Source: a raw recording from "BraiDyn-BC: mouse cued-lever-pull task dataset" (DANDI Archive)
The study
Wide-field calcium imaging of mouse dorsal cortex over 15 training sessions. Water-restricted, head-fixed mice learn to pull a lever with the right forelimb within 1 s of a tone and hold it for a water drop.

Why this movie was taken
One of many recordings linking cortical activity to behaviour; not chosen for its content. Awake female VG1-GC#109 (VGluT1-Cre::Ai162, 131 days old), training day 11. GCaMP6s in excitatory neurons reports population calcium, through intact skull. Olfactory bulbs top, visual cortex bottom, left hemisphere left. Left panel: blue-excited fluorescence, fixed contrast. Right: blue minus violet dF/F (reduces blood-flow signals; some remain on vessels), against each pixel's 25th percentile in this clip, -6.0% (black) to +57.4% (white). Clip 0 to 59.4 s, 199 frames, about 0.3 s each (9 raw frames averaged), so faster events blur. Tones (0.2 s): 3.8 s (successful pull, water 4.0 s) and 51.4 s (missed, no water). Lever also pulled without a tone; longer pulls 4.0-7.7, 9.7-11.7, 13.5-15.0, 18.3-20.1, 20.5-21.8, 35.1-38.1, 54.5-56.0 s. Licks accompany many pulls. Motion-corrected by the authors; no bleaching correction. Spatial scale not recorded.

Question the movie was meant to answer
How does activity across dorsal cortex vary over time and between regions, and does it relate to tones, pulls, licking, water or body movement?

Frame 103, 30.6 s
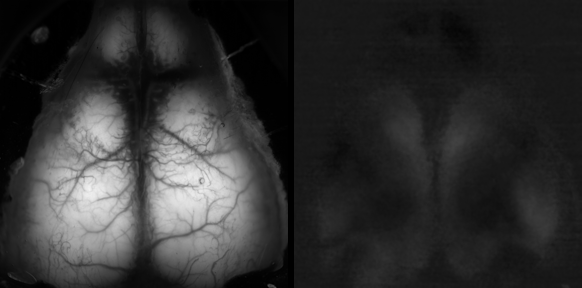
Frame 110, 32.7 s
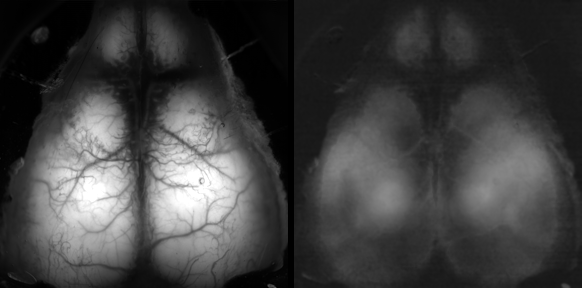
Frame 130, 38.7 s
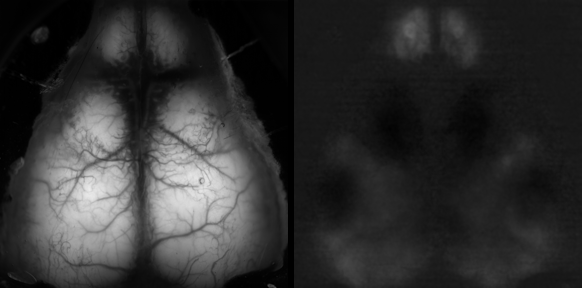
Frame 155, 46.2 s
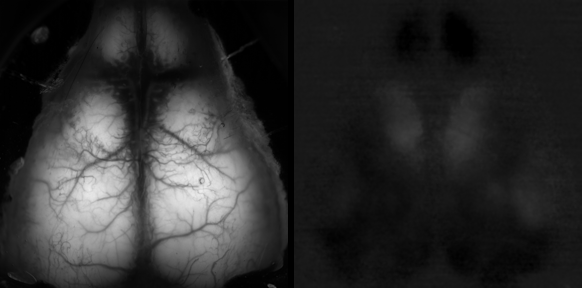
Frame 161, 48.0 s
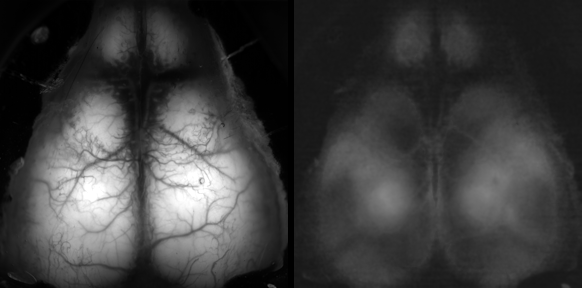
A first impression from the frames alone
Probable barrel area switches from active territory to a sharply bounded quiet pocket within an active surround. Seen: lateral cortex is among the brightest at 33.9 s, yet by 37.2 s a rounded pocket near there is quiet, and at 38.7-39.0 s it is darker than its surroundings on both sides. Similar pockets occur at 11.7, 15.6, 21.9 and 55.8 s. Inference: whisker input stops before limb input, the region is actively inhibited during body movement or licking, or it is depressed after strong firing. Weaker bouts without a preceding huge lateral response also produce the pocket, so fatigue alone is unlikely.

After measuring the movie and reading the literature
Lateral cortex quiets early during sustained movement
In three recordings of one mouse, a patch on each side that is probably whisker-touch cortex brightens less, or more briefly, during body movement than the limb-touch cortex beside it, so it can look like a dark pocket; the cause was not tested.

What is missing comes first. Whisking was not measured here, no whisker map of this mouse was available, and inhibition cannot be read from excitatory calcium. What follows is a pattern in one mouse, and its cause is untested.

During many pulls, most somatosensory cortex brightens and stays bright, but an oval on each side fades early. The reader saw this correctly. The left patch reaches 47.5% at 33.9 s, and by 36.9 s it is at 4.5% while central, limb-like cortex remains near 20%. The index is below -4 in 15 of 15 named frames on the left and 14 of 15 on the right, and at 4 of 4 other named times. By bout it appears in 10 of 11 on the left and 9 of 11 on the right. The blue channel alone shows it, and clipping or averaging could not make so large a difference. The edge is graded, and the left pocket is open laterally.

The pocket is relative quiet. In this movie the patch still rises 7-10% with movement. At isolated pulls it peaks at about 0.3 s and has roughly halved by 1.8 s, while central cortex holds; day 10 agrees, rest shows no clear transient. The fall after 34 s has a time constant near 1.2 s, somewhat faster than frontal cortex at 1.6 s, and needs no added inhibition.

All three recordings of this mouse show it, most clearly at rest, where left central cortex follows body load at r = 0.95 and the patch at 0.13. Pockets without detected licks make licking unnecessary. Fatigue may contribute: depth grows with the preceding peak, yet a pocket forms after a 7% peak. On the right in the main movie the body-load relation is weak.

None of three other mice shows the enclosed oval. Two have a lateral deficit as large by ratio as the main movie; one has none. A general claim about mice is not supported.

Barrel identity rests on position, coupling to the mirror patch and, in three of four analyses, to medial frontal cortex; in quiet rest that coupling was only 0.15. Secondary somatosensory or nose cortex remains possible.

The source passages read do not describe it. Nearest is wide-field voltage imaging in which running correlates positively with limb and negatively with barrel cortex, variably between animals (PMC5883328). Two-photon work found sustained barrel increases with running (PMC6565743). What is left as new is one mouse's calcium example with an oval outline: a new case of a known kind. Whisker video and the same animal's whisker-stimulation map, which the dataset is described as containing, would decide it.

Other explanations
1. Active inhibition during movement (about 20% as a real contributor). For: PMC5883328 reports that running hyperpolarises S1b. Against: at rest the mean pocket signal in movement (4.7% L and R) is little different from quiet (4.9 L, 5.6 R); blue-only 3.5/4.3 against 3.3/4.1. Untested: excitatory calcium cannot exclude it.
2. Whisking stops before limb movement. Compatible with the best explanation; untested, no whisker measure.
3. Lick-linked suppression (under 5% as main cause). Against: pockets occur in 2 of 2 same-mouse movies with no detected licks (the task-day sensor may have failed).
4. Fatigue after strong firing (about 10-15% as contributor). For: r -0.62 L, -0.48 R, n=11 bouts. Against as sole cause: -9.8 after only a 7% peak.
5. Blood flow or subtraction (under 3%): blue-only r 0.97.
6. Poor expression or cement (under 2%): same pixels reach 48%.
7. SSs or nose/mouth cortex rather than barrel (about 25%). Lateral position, no map.
8. Processing. Nine-frame averaging and slow GCaMP6s smooth timing, so lags under about 0.3 s are not read. The per-pixel 25th-percentile baseline shifts absolute levels, but active-minus-quiet differences do not depend on that offset. The display clips some pixels at both ends: the 34 s peak may be understated, and low values near the floor in the rest movie (to -7.4 with floor -8.1) are partly clipped. This cannot create a 10-20% central/pocket difference. There is no depth projection beyond wide-field scatter. Each clip is 60 s of a longer session, so frequency across sessions is unknown.

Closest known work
PMC5883328 (Shimaoka 2018; opened at passages): nearest. Wide-field voltage imaging; running correlates positively with limb sensorimotor and auditory cortex, negatively in a band through barrel cortex and LM. Same: barrel deficit beside limb activation, variable between sessions and animals. Differs: voltage, running, barrel mapped by air puff, hyperpolarisation only. Left as new: a calcium example in a head-fixed lever-pull set-up, with an onset transient (2 of 3 recordings), a visible oval outline and no clear mean drop, in one mouse and with barrel identity only inferred.
PMC6565743 (Ayaz 2019; opened at passages): two-photon barrel neurons increase with running, sustained; few respond to whisking alone. Partly opposite to our reading.
PMC10120783 (opened at passages): wide-field calcium, walking; largest steady-walk increases in S1 nodes; lateral parietal nodes, probably barrel, change connectivity at start. No pocket in passages read.
PMC9671502 (opened at passages): self-initiated lever pulls; limb and barrel regions used for pre-pull decoding. No pocket in passages read.
PMC8285666 (opened at passages): transient suppression of orofacial, not whisker, cortex during delayed licking.

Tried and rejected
- Automatic pocket-minimum search: on the right it landed at the lateral edge of the box, so fixed ROIs were used.
- ICA for lateral patches: some peaks are uncertain, mainly in GC#60, so other-mouse ROIs are approximate.
- Whole-trace cross-correlation, pocket versus central: flat peak at lags 0 to +1 frame, uninformative.
- Rest 'onsets' mix continuing movement; no clear transient.
- An earlier wording, that the lateral deficit in other mice is weaker, was dropped: by ratio, two of three equal or exceed the main movie.
- Rejected as sole cause: fatigue, licking, blood flow.

